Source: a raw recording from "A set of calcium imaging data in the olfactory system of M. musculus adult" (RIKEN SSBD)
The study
In vivo two-photon GCaMP imaging of the adult mouse olfactory system, from sensory neurons to mitral/tufted (M/T) cells, comparing activity during nasal airflow (natural breathing, artificial sniffing or continuous flow) and during odors at several dilutions.

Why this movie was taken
It is one trial of a series pairing benzaldehyde or valeraldehyde (1:100) with periodic or continuous airflow. Here the labels indicate benzaldehyde 1:100 with continuous airflow in place of sniff pulses; the odor itself may be pulsed. The signal is from M/T cells, inferred to be dendrites in glomeruli; GCaMP variant and mouse genotype are not given. Both panels show the same 509 x 24 µm strip, 0.66 µm per displayed pixel. Top: fluorescence (gray), lightly smoothed. Bottom: dF/F against the mean of 47-52 s, 4 µm blur: black no change, red +30%, yellow +80%, white +150% or more, blue -25%, cyan -50%. There are 207 frames, 0.106 s apart, each the mean of 3 scans, from 47.0 to 68.8 s of a 76 s recording. Odor onset is not recorded; about 54 s is inferred from other trials of the series. Motion and bleaching are uncorrected and detector offset is not subtracted.

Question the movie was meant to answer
Does M/T-cell calcium signal change around odor delivery under continuous airflow, and if so when, where and in which direction?

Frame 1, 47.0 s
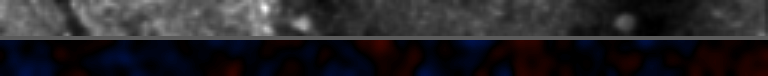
The strip crosses the input layer of the olfactory bulb, where mitral and tufted (M/T) cells spread their apical dendrites inside glomeruli. Each glomerulus gathers axons from sensory neurons sharing one odorant receptor. Those axons excite the dendrites with glutamate, directly and through external tufted cells, while periglomerular and short-axon cells inhibit them. GCaMP in the M/T cells therefore reports the balance of drive and inhibition as calcium, more slowly than the spikes themselves.

In other work, sensory neurons also respond to airflow, so sniffing imposes a rhythm on the bulb even without odor. Continuous flow removes the imposed pulses, and the trial asks whether benzaldehyde then raises or lowers M/T calcium, and in which glomeruli.

The dendrites are now at baseline. Finely textured neuropil, probably glomerular tufts, is brighter on one side of the strip and dimmer on the other; expression, depth or resting calcium could explain that difference. A dark cleft through the bright neuropil may be a vessel or a glomerular border. Two compact bodies, each roughly 10–15 µm wide, are probably juxtaglomerular tufted-cell somata: a bright one in the narrow gap between bright and dim neuropil, and a round one at the edge of the dark gap beyond the dim neuropil. Weak dF/F patches of both signs follow no glomerular outline, as expected from noise and small spontaneous fluctuations, so no coordinated response is evident.

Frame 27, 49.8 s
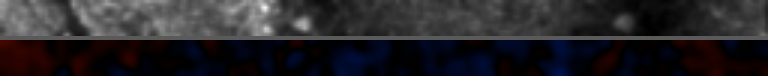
M/T dendrites are still at baseline, but their resting activity is partly organised by compartment. The dim neuropil between the bright neuropil and the dark gap holding the round soma brightens by about 5% along some 170 µm near 47.4 s and again near 49.3 s. It falls back by 48.0 s, and by 49.8 s most of it is slightly below the mean. Its parts rise and fall together (correlations of 0.6–0.8), yet share almost nothing with the bright neuropil or with the neuropil past the soma. Neuropil on the two sides of the dark cleft also fluctuates almost independently (correlation near 0.1–0.2), which favours the cleft being a glomerular border.

Such brief, bounded swings probably reflect tufts sharing input. In other work, external tufted cells burst spontaneously, and gap junctions and glutamate spillover synchronise dendrites within a glomerulus. Airflow-driven input could add to this. The tissue does not shift measurably, so sideways movement is an unlikely cause. Since nothing persists or spreads, these swings set the background an odor response must exceed.

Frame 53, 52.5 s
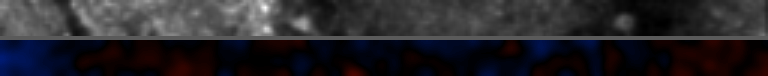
M/T dendrites remain at baseline, with small swings in different compartments that neither build nor spread. The largest are past the round soma, where the neuropil dips to about −7% at 50.2 s, rises to about +9% at 51.3 s and again to about +7% near 52.0 s, then eases by 52.5 s. Beyond the dark cleft, at the other end of the strip, calcium is about 5% up at 49.8 s, back near its mean by 50.2 s, and dips to about −7% at 52.5 s. The bright neuropil across the cleft stays within 1% of its mean during that dip, again in keeping with a glomerular border there.

The rises and dips probably reflect spontaneous bursts and pauses or brief periglomerular inhibition, though noise could contribute, most of all in the dim neuropil past the soma. No common rhythm links the compartments: the 0.6 s oscillation that periodic airflow imposes on this strip before odor in another trial is absent here, as expected if continuous flow no longer paces sensory input. The 52.5 s dip precedes the inferred odor onset and has not yet lasted, so it is not evidence of odor-evoked suppression.

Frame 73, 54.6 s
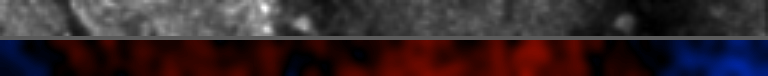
M/T dendrites now change together in a pattern that fits the start of an odor response: excitation in the middle of the strip, with a possible fall past the round soma. Until 54.5 s only patchy flicker continued, and the dip beyond the cleft had faded by 52.8 s. By 54.6 s calcium is up about 5% across the bright neuropil and about 8–11% in the dim neuropil, highest toward the round soma and already above any earlier swing. Past that soma it has slid over about 0.2 s to roughly −9%, slightly beyond its earlier dips. Beyond the cleft it is only about −3%, still within resting scatter.

The timing fits the inferred onset near 54 s. Benzaldehyde-sensitive sensory axons are probably driving the rising tufts, while periglomerular and short-axon cells may inhibit the falling ones. A fall this fast would imply that ongoing firing or airflow-driven input had been sustaining resting calcium there; withdrawal of that input could also lower it. Structures stay in place and the signs are opposite, which argues against a bulk shift, though a slight focus change remains possible until the pattern persists.

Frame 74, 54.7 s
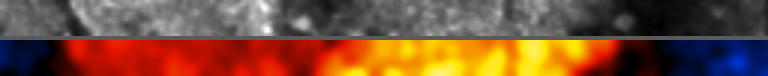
Mitral and tufted tufts in the middle of the strip are now strongly excited. In about 0.1 s calcium in the dim neuropil climbs from about +10% to roughly +65–75% along nearly 200 µm, while the bright neuropil reaches only about +25%. The dim tufts rise almost together, with no front crossing them at this sampling, which suggests shared sensory input rather than a spreading wave. Glutamate from sensory axons, probably amplified by external tufted cells, would depolarise the tufts and open calcium channels. The weaker fractional rise in the bright neuropil could mean less sensitive receptors or a higher resting signal.

Excitation stops at the cleft and near the dark gap, where the round soma barely changes. Past the soma calcium stays near −10% and has not deepened much, so suppression is not simply scaling with neighbouring excitation. Beyond the cleft it is only about −4%, not yet clearly below rest. The excited and suppressed compartments keep their signs while structures hold position, making a focus shift less likely than at 54.6 s.

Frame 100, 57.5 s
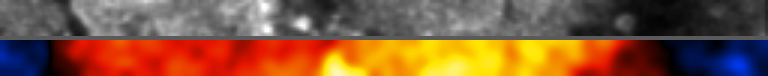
M/T tufts hold a patterned odor response for about 3 s, and it beats with a regular rhythm. Calcium in the dim neuropil peaks near +140% at 55.0–55.5 s, then swings about every 0.6 s: peaks of roughly +120% at 56.1 s, +105% at 56.8 s and +95% at 57.3 s, with troughs of about +85%, +65% and +60% between them. The bright neuropil beats at the same interval between about +20% and +35%, some 0.1 s later. The interval equals one artificial sniff of the periodic trials, yet no such rhythm existed before odor, so the odor itself is probably arriving in pulses. In other work, M/T neurons follow odor pulses at such rates and faster (PMC9145232). Receptor adaptation or growing inhibition could explain the falling peaks.

Fine processes between the gap and the dim tuft become visible, beat with the tuft and mostly stay above it, probably through stronger drive. The compact body nearer the bright neuropil rises to about +45% and beats less, as expected of a soma that smooths fast input.

Beyond the cleft, calcium is briefly near or just above rest at 55.0–55.1 s, then stays near −10%; past the soma it is mostly −5 to −12%, nearly lifting at 56.4 s. Such persistence, with structures in place, favours sustained inhibition or lost tonic input over a focus shift.

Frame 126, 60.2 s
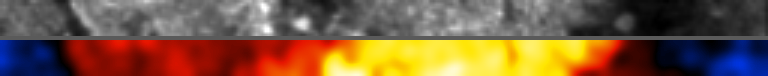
The M/T tufts keep responding about 6 s after the inferred onset, and they still beat every 0.6 s. The dim neuropil peaks near +100% at 57.9 s and then about +85% at 58.6, 59.1 and 59.7 s, with troughs settling near +50% at 57.6, 58.2, 58.9, 59.4 and 60.0 s; at 60.2 s it is climbing again, at about +90%. The earlier decline in peaks has slowed, so adaptation or inhibition seems to be near balance with a repeating drive. With nearly six samples per beat the rhythm is well resolved. So steady an interval points to pulsed odor rather than irregular breathing or bursting external tufted cells.

The bright neuropil beats between about +16% and +33%, still some 0.1 s behind the dim tufts, so it can be low while they are already high. Different receptor kinetics or local inhibition could produce that lag. The fine processes beat with the dim tufts.

Suppression persists at both ends, near −10%, and it too is paced. Past the soma it deepens just after each dim peak and eases near each trough, which fits inhibition driven by active glomeruli on every pulse. Beyond the cleft calcium rises and falls with the bright neuropil, more strongly close to it, so scattered light from there could supply much of that ripple.

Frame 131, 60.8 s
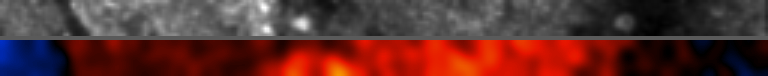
M/T tufts lose much of their excitation in about 0.4 s, reaching their lowest calcium since the response built up. The dim neuropil makes one more beat, to about +97% at 60.4 s, then falls almost together to roughly +28% by 60.8 s. The bright neuropil peaks near +30% at 60.4–60.5 s, then drops to about +10%. The fall begins like any other beat, but by 60.7 s it has undercut the usual trough near +50%. It fits a sharp loss of excitatory drive, with calcium extrusion and GCaMP unbinding setting the decay. This could be odor offset or one unusually deep trough; only a missing next beat would distinguish them.

The fine processes, at about +40%, and the compact body in the gap, at about +30%, now match or exceed the dim tufts, consistent with slower clearance or more persistent drive.

The two suppressed ends diverge. Past the soma, suppression has lifted to baseline as excitation falls, again favouring activity-driven inhibition. Beyond the cleft it eases to about −5% at 60.4 s with the last bright-neuropil beat but is back near −10% by 60.8 s, so a single inhibitory signal tied to the dim tufts cannot explain both.

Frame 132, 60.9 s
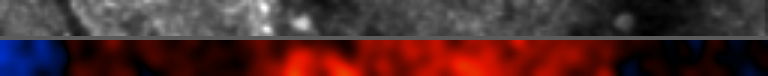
M/T tufts keep losing calcium, now far below every trough of the response. In about 0.1 s the dim neuropil falls from roughly +28% to about +20%, reaching about +13% in its tapering edge nearest the round soma, which was the weaker part throughout. The bright neuropil is almost back to baseline, at about +5%. A continuing fall to this depth, at less than half the usual trough, makes odor offset more likely than another beat, though a rebound would still overturn that.

The fine processes have dropped as well, to about +28%, and are converging on the dim tufts, which weakens the case for more persistent drive or slow clearance there. The compact body beside the bright neuropil stays near +30% and now stands above both, so it is the one structure that keeps its calcium.

Beyond the cleft, suppression holds near −12% although neighbouring excitation has almost gone, so it probably has its own source or a slower recovery. Past the soma, calcium stays at baseline.

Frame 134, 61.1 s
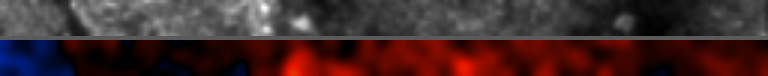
M/T tufts keep clearing calcium with no sign of renewed drive. The dim neuropil eases from about +20% to roughly +13%, a slower fall than the initial drop, as expected if input has mostly ended and calcium extrusion and GCaMP unbinding now shape the tail. The bright neuropil sits around baseline. Offset remains the better reading, though 0.2 s is too short to exclude another pulse.

The fine processes have fallen to about +15% with the dim tufts, so they do not lag. The compact body in the gap beside the bright neuropil does, at about +25%. If it is a juxtaglomerular soma, its small surface relative to its volume would slow calcium clearance compared with thin dendrites; longer firing there is the alternative. One small spot within the dim tufts also stays near +30%.

Past the soma, calcium climbs from baseline to a weak, broad rise of about +5% at 61.0 s and +8% at 61.1 s. Release from inhibition with slight rebound could produce this, but it is no larger than pre-odor swings. Beyond the cleft, suppression eases slightly to about −8% but persists, so the two suppressed compartments recover on different timescales.

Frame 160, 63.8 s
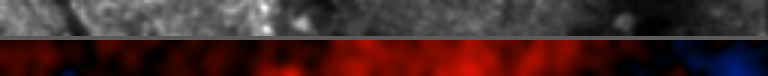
M/T tufts have left the strong response but have not returned to rest. The dim neuropil bottoms out near +11% at 61.2–61.4 s and then holds about +12–18% to 63.8 s, without any beat. Each earlier trough recovered within about 0.3 s, so more than four missing beats strongly support odor offset. A plateau this long no longer fits the simple clearance tail proposed at 61.1 s. Weak ongoing drive, from lingering odor or external tufted bursting, may sustain it, though uncorrected baseline drift could contribute.

The compact body in the gap falls more slowly than the tufts and reaches their level by about 61.6–61.9 s, some 0.8 s after the tufts had lost most of their calcium. It settles at a similar level, which favours slower clearance or a short after-discharge over lasting extra drive.

Beyond the cleft, suppression largely lifts by 61.5–62.0 s and gives way to a weak rise, about +7% by 63.8 s, while the bright neuropil climbs from baseline to about +4%. Past the soma, the weak rise of about 5–8% lasts until about 61.8 s, then fades; calcium is near −4% at 63.8 s, within its resting scatter, so this brief dip is probably spontaneous.

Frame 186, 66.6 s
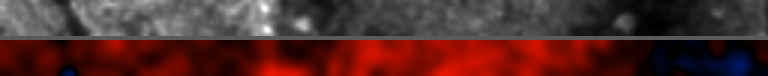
M/T tufts stay in a weakly raised state, with no second response like the first and no 0.6 s beat. The dim neuropil holds near +14–18% to 65.7 s, then climbs to about +20% by 66.1–66.6 s. Passive calcium clearance cannot produce that rise. Meanwhile the bright neuropil climbs steadily from about +4% to +10%, and the neuropil beyond the cleft from about +7% to +9–12%. So gradual and shared a rise differs from the odor response and could be a slow gain in excitability, lingering odor or baseline drift.

The compact body in the gap stays level at about +9–16%. Past the soma, calcium flickers around baseline, at about +7% at 65.2 s and −4% at 65.5 s. These swings are no larger than those before odor and follow no consistent opposite course to the dim tufts, so they say nothing firm about activity-driven inhibition.

A small raised patch persists at the gap's bright edge, at about +20%. The tissue has moved sideways by less than about 0.1 µm, too little to explain it, but a slight focus change could, so it does not clearly show local calcium change.

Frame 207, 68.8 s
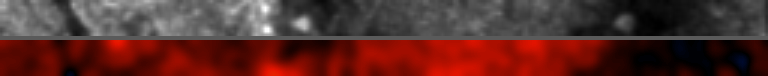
M/T tufts end the movie in the same weakly raised state, with no second odor response. The dim neuropil stays near +20%, with a high of about +25% at 67.0 s (locally above +35% at 66.9 s), a slight sag to +17% at 68.4 s and recovery by 68.8 s. About 8 s after the abrupt fall, this lack of decay rules out slow calcium clearance alone. The bright neuropil, at about +13%, and the once-suppressed compartment beyond the cleft, at about +11–15%, have crept up together. A general rise in excitability after the odor may contribute, as may weak residual drive or slow baseline or focus drift.

Past the soma, calcium stays around baseline, reaching about +8% at 68.3–68.4 s, within its resting scatter, so it shows no clear inhibition tied to the dim tufts at this stage.

In this trial, M/T calcium changed under continuous flow from about 54.6 to 60.8 s: strong excitation mid-strip, weaker in the bright neuropil, and suppression at both ends, with the excitation beating every 0.6 s although the flow was continuous.

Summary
Odorant-sensitive sensory axons excite mitral and tufted (M/T) dendrites inside glomeruli, while periglomerular and short-axon cells inhibit them; GCaMP in the M/T cells reports the balance as calcium. From 47.0 to 54.5 s the dendrites showed only small swings, partly bounded by compartment and without a common rhythm. By 54.6 s calcium rose mid-strip and had begun to fall past the round soma; beyond the cleft suppression became clear only after 55.2 s. The dim neuropil reached about +140% at 55.0–55.5 s, then beat every 0.6 s, its peaks falling to about +85–100% and its troughs to about +50%. The bright neuropil beat more weakly, about 0.1 s later. Excitation collapsed between 60.4 and 60.9 s and did not rebound, probably marking odor offset; five other trials, with either odor and either airflow, drop near the same time. Suppression past the soma lifted by 60.8 s, whereas beyond the cleft it lasted until about 61.5–62.0 s. The dim tufts then stayed near +12–25% to 68.8 s, while the bright neuropil and the compartment beyond the cleft crept up to about +12%. Weak continuing drive or uncorrected baseline or focus drift could explain this.

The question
Yes: M/T calcium changed in both directions, from about 54.6 to 60.8 s. The dim mid-strip neuropil was strongly excited and the bright neuropil weakly, while the compartments beyond the cleft and past the soma fell to about −10%. The 47.0 s frame shows rest, 54.6 s the onset, 60.2 s the full pattern and 61.1 s the collapse with suppression left only beyond the cleft.

The answer is clear for timing, place and direction, but partial for cause. A second trial of the same odor and airflow gave the same pattern, but neither is a blank, stimulus times are not recorded, and the odor is probably pulsed. Uncorrected offset makes amplitudes approximate.

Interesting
1. The two suppressed compartments behaved differently. Past the soma, calcium dipped just after each dim-tuft peak and recovered as soon as excitation ended; beyond the cleft, suppression outlasted excitation by about a second. They may receive separate inhibition, or one may lose tonic sensory input. I am fairly sure of the difference, which the second trial repeats, and unsure of the cause; light from the bright neuropil may add to the ripple beyond the cleft. Sensory-axon imaging and local GABA-receptor block would test it.

2. Excitation beat every 0.6 s during continuous flow, the interval of the imposed sniffs in the periodic trials, although no such rhythm preceded the odor. In the second trial the beats shifted together with response onset, which points to pulsed odor delivery rather than breathing or external tufted bursting. In other work M/T neurons follow odor pulses up to 20 Hz (PMC9145232). The rhythm is certain, its source probable; valve timing and respiration records would settle it. The bright neuropil's 0.1 s lag could reflect different receptor kinetics or inhibition.

3. A compact body in the gap beside the bright neuropil kept its calcium after the fall, as at 61.1 s: it lost half about 0.3–0.4 s later than the dendrites and matched the dim tufts by 61.6–61.9 s. It may be a juxtaglomerular tufted-cell soma that clears calcium more slowly, or one that fires longer. Confidence in the lag is fair, since the second trial repeats it, but low in the cause. Sparse labelling and decay times after brief stimulation would test it.

